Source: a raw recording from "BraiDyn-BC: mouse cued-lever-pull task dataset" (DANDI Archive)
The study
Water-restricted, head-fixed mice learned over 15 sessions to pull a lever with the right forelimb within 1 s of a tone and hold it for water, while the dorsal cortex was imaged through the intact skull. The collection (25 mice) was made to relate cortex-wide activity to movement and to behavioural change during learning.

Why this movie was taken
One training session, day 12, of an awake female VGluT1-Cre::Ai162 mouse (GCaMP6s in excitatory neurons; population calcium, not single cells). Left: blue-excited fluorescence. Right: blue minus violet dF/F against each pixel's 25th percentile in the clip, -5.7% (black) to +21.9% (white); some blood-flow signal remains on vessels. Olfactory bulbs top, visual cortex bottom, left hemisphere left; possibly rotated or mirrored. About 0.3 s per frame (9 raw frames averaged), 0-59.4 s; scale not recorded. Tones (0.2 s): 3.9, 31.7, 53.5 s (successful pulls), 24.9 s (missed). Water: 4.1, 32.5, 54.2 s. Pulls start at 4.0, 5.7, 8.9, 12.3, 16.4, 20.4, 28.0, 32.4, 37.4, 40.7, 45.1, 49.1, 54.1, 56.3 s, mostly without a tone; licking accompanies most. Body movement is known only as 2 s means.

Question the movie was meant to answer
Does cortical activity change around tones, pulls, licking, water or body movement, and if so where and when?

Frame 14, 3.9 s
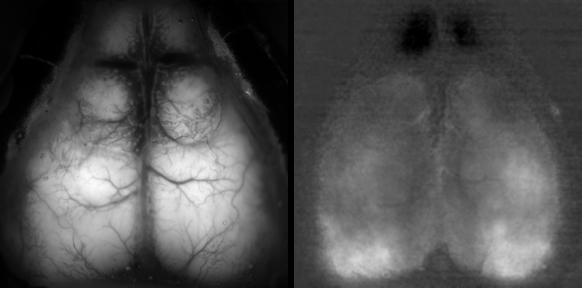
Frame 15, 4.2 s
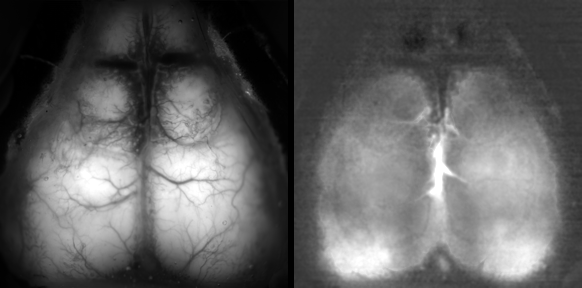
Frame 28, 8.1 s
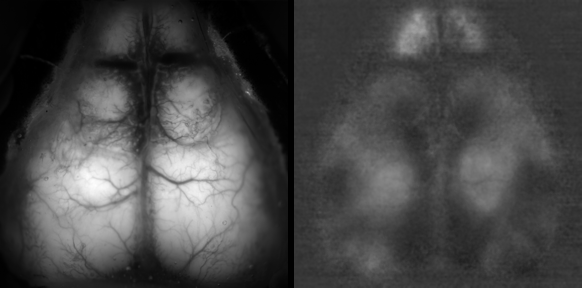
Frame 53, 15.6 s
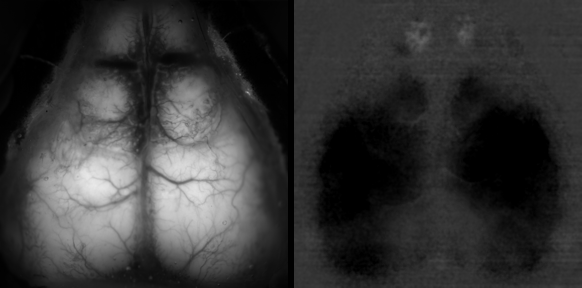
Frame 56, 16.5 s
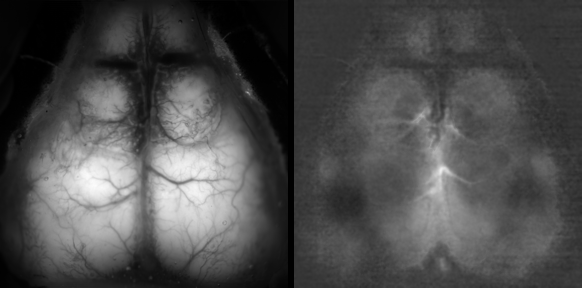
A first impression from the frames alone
Medial cortex switches on while lateral sensorimotor cortex is suppressed, before many but not all pulls. At 11.4-11.7 s retrosplenial cortex is strongly active on both sides while limb and lateral somatosensory cortex is well below baseline; the pull comes at 12.3 s. The sinus is darker than the strips beside it, which argues against a venous source. The same opposed pattern appears at 15.9, 20.1, 32.1, 40.5 and 48.6 s, each before a pull, and more weakly at 58.8-59.1 s with no listed pull before the clip ends. It is not evident before 28.0 or 54.1 s. Inference: it may be a distinct network state of quiet wakefulness from which movement often starts, not a pull command. Six recurrences in one minute, with a sign reversal between medial and lateral cortex, go beyond what the background describes.

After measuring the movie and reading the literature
Midline cortex lights up between some lever pulls
Between movements, a strip of cortex along the midline of this mouse's brain repeatedly became active while the limb areas at the sides were quiet; pulls often followed, but no more reliably than the mouse's regular pulling rhythm would explain, and in three other mice the pattern mostly came without a pull or lick soon after.

The pattern is real. At 11.4-12.0 s retrosplenial cortex rises to +10.5% on both sides, with the medial strip in front of it, while lateral sensorimotor cortex reaches -3.1%. A blind rule finds 9 such events in the minute. The movie does not shift, and the medial rise is in the blue channel with little violet change.

Processing could not have made the medial rise, but it exaggerates the lateral 'suppression'. A 25th-percentile baseline makes about a quarter of lateral frames negative by construction, and violet subtraction roughly doubles the trough in the two largest events. Averaging to 0.3 s blurs onsets: the 40.5 and 45.0 s frames overlap the pulls they were thought to precede. The excerpt is one minute of a 30 min session.

'Switch' overstates it. At 15.9, 20.1 and 40.5 s lateral cortex was already low and barely changed as medial cortex stepped up. The two regions correlate positively in 6 of 6 clips.

Does it announce a pull? All 8 events with enough follow-up led to a pull or lick within 1.2 s, but only 5 of 12 bouts were cleanly preceded. The mouse pulls about every 4 s and lateral cortex decays after each pull, so late-interval events precede pulls anyway. At matched time since the last bout, permuting outcomes between gaps, the medial signal did not predict movement: p=0.135 in lateral-low frames, 0.70 in all quiet frames, 0.20 with the same mouse's three sessions pooled. Violet alone did (p=0.002), and bulb and visual signals fall before bouts, which fits a broader arousal or small-movement change.

The pattern recurs in 5 of 5 other movies. In the same mouse on days 13 and 15, 8 of 11 events were followed; in three other mice, 2 of 16. A between-movement activity pattern fits best. This supports the reader's guess that it is not a pull command. That medial and lateral parts form one state, and what causes it, are untested. Unlogged paw, nose or whisker movement remains possible, since the source reports forepaws and nose moving before pulls.

The source passages do not describe it, though Fig. 7c might show it. The nearest opened result is a parietal-retrosplenial motif active 1 s before forepaw movements (PMC12871110); stereotyped pre-pull activity is also known (PMC9671502). What remains new is small: the medial event coinciding with the lateral trough, with little link to movement in three other mice.

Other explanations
1. Pulling rhythm explains the entire pull link. For: the gap-permutation tests above; frames at the same time since the last bout but with low RSC were followed 55% (main) and 84% and 60% (same mouse, other days) of the time. Against: 8/8 in the main movie; lateral-low frames 10/10 with RSC high against 14/30 with RSC low (autocorrelated); within-gap RSC rise +2.3 points, 8/10 gaps, p=0.04, but the same test is null on the mouse's other days (+1.2, p=0.38; -0.1, p=0.93). The circular-shift result (8 vs 1.9 expected) does not control for rhythm. About 70%. This rival leaves the spatial pattern intact.
2. Unlogged small movement or arousal change. For: the source says forepaws and nose start before pulls and RSPagl follows pupil dilation; before bouts in the main clip the bulb (0/10 gaps up, p=0.002) and visual cortex (2/10 up, p=0.03) fall as well, so more than the medial-lateral axis changes; violet rises in RSC (+0.6, 8/10, p=0.014) and lateral cortex (+1.6, 10/10, p=0.002). Load was not low everywhere: 1.5, 1.3, 0.8 and 1.0 in the 2 s bins of the 20.1, 40.5, 45.0 and 48.6 s events, bins which also contain the pulls. Against: load 0.1 in three event bins. About 35% that it triggers many events.
3. Blood flow. For: sinus and vessels light up from movement onset; violet RSC alone separates frames soon before movement at matched time (p=0.002) when corrected RSC does not; subtraction deepens the lateral trough. Against: RSC exceeds the adjacent posterior sinus ROI (10.5 vs 8.5%, 11.3 vs 8.5%) and violet in RSC is small during events. About 5% for the medial rise; a real contributor to the lateral 'suppression'.
4. Pull command or reciprocal switch: about 5%.
Rivals 1 and 2 are not exclusive.

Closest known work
All opened and read in passages only.
Nearest: PMC12871110 (Shank3 preprint 2026). Same: widefield motifs confined to parietal and retrosplenial areas (motif 10), more active 1 s before spontaneous forepaw movement in wild types; motif 1 a localized retrosplenial burst. Differs: no lateral trough or event-by-event follow-up in passages read.
PMC9671502 (Mitelut 2022). Same: cortex-wide calcium before self-initiated lever pulls, with one negative phase before pulls, limb cortex most informative, and a warning that repeated recent pulls create oscillations. Differs: averages and decoding, no discrete medial event described.
PMC10120783: before spontaneous locomotion, marginal activation decreases then a ramp outside anterior M2; no medial/lateral reversal.
PMC10592480: variable activity in quiet rest that falls before locomotion, in anterior lateral frontal cortex.
PMC11116703: retrosplenial components, commoner under anaesthesia than awake.
PMC13313688: RSC first in context discrimination after whisker stimuli.
Left as new: co-occurrence of the medial event with the lateral trough between uncued pulls, and its weak link to movement in three other mice.

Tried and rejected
Motion, repeated frames, saturation: rejected. Vascular source of the RSC rise: rejected, though violet does rise before bouts. Simultaneous switch: rejected for most events. Standing anticorrelation: rejected, 6 of 6 positive. Pull link in other mice: 2 of 16 events. Pull link beyond rhythm: not supported. My earlier nominal product of matched rates (about 0.007) assumed independence, which does not hold, and is withdrawn. Thresholds of 2, 3, 4% and windows of 0.6-1.5 s: in the main movie 5/9 and 6/9 at 2% with 0.6 and 0.9 s, 6/7 to 8/8 otherwise; counting only events whose averaging window ends before onset, 3/7 to 6/6. ROI shifts of 5 px leave the main result at 8/8. ROIs are hand-placed rectangles, least exact for mouse 85.

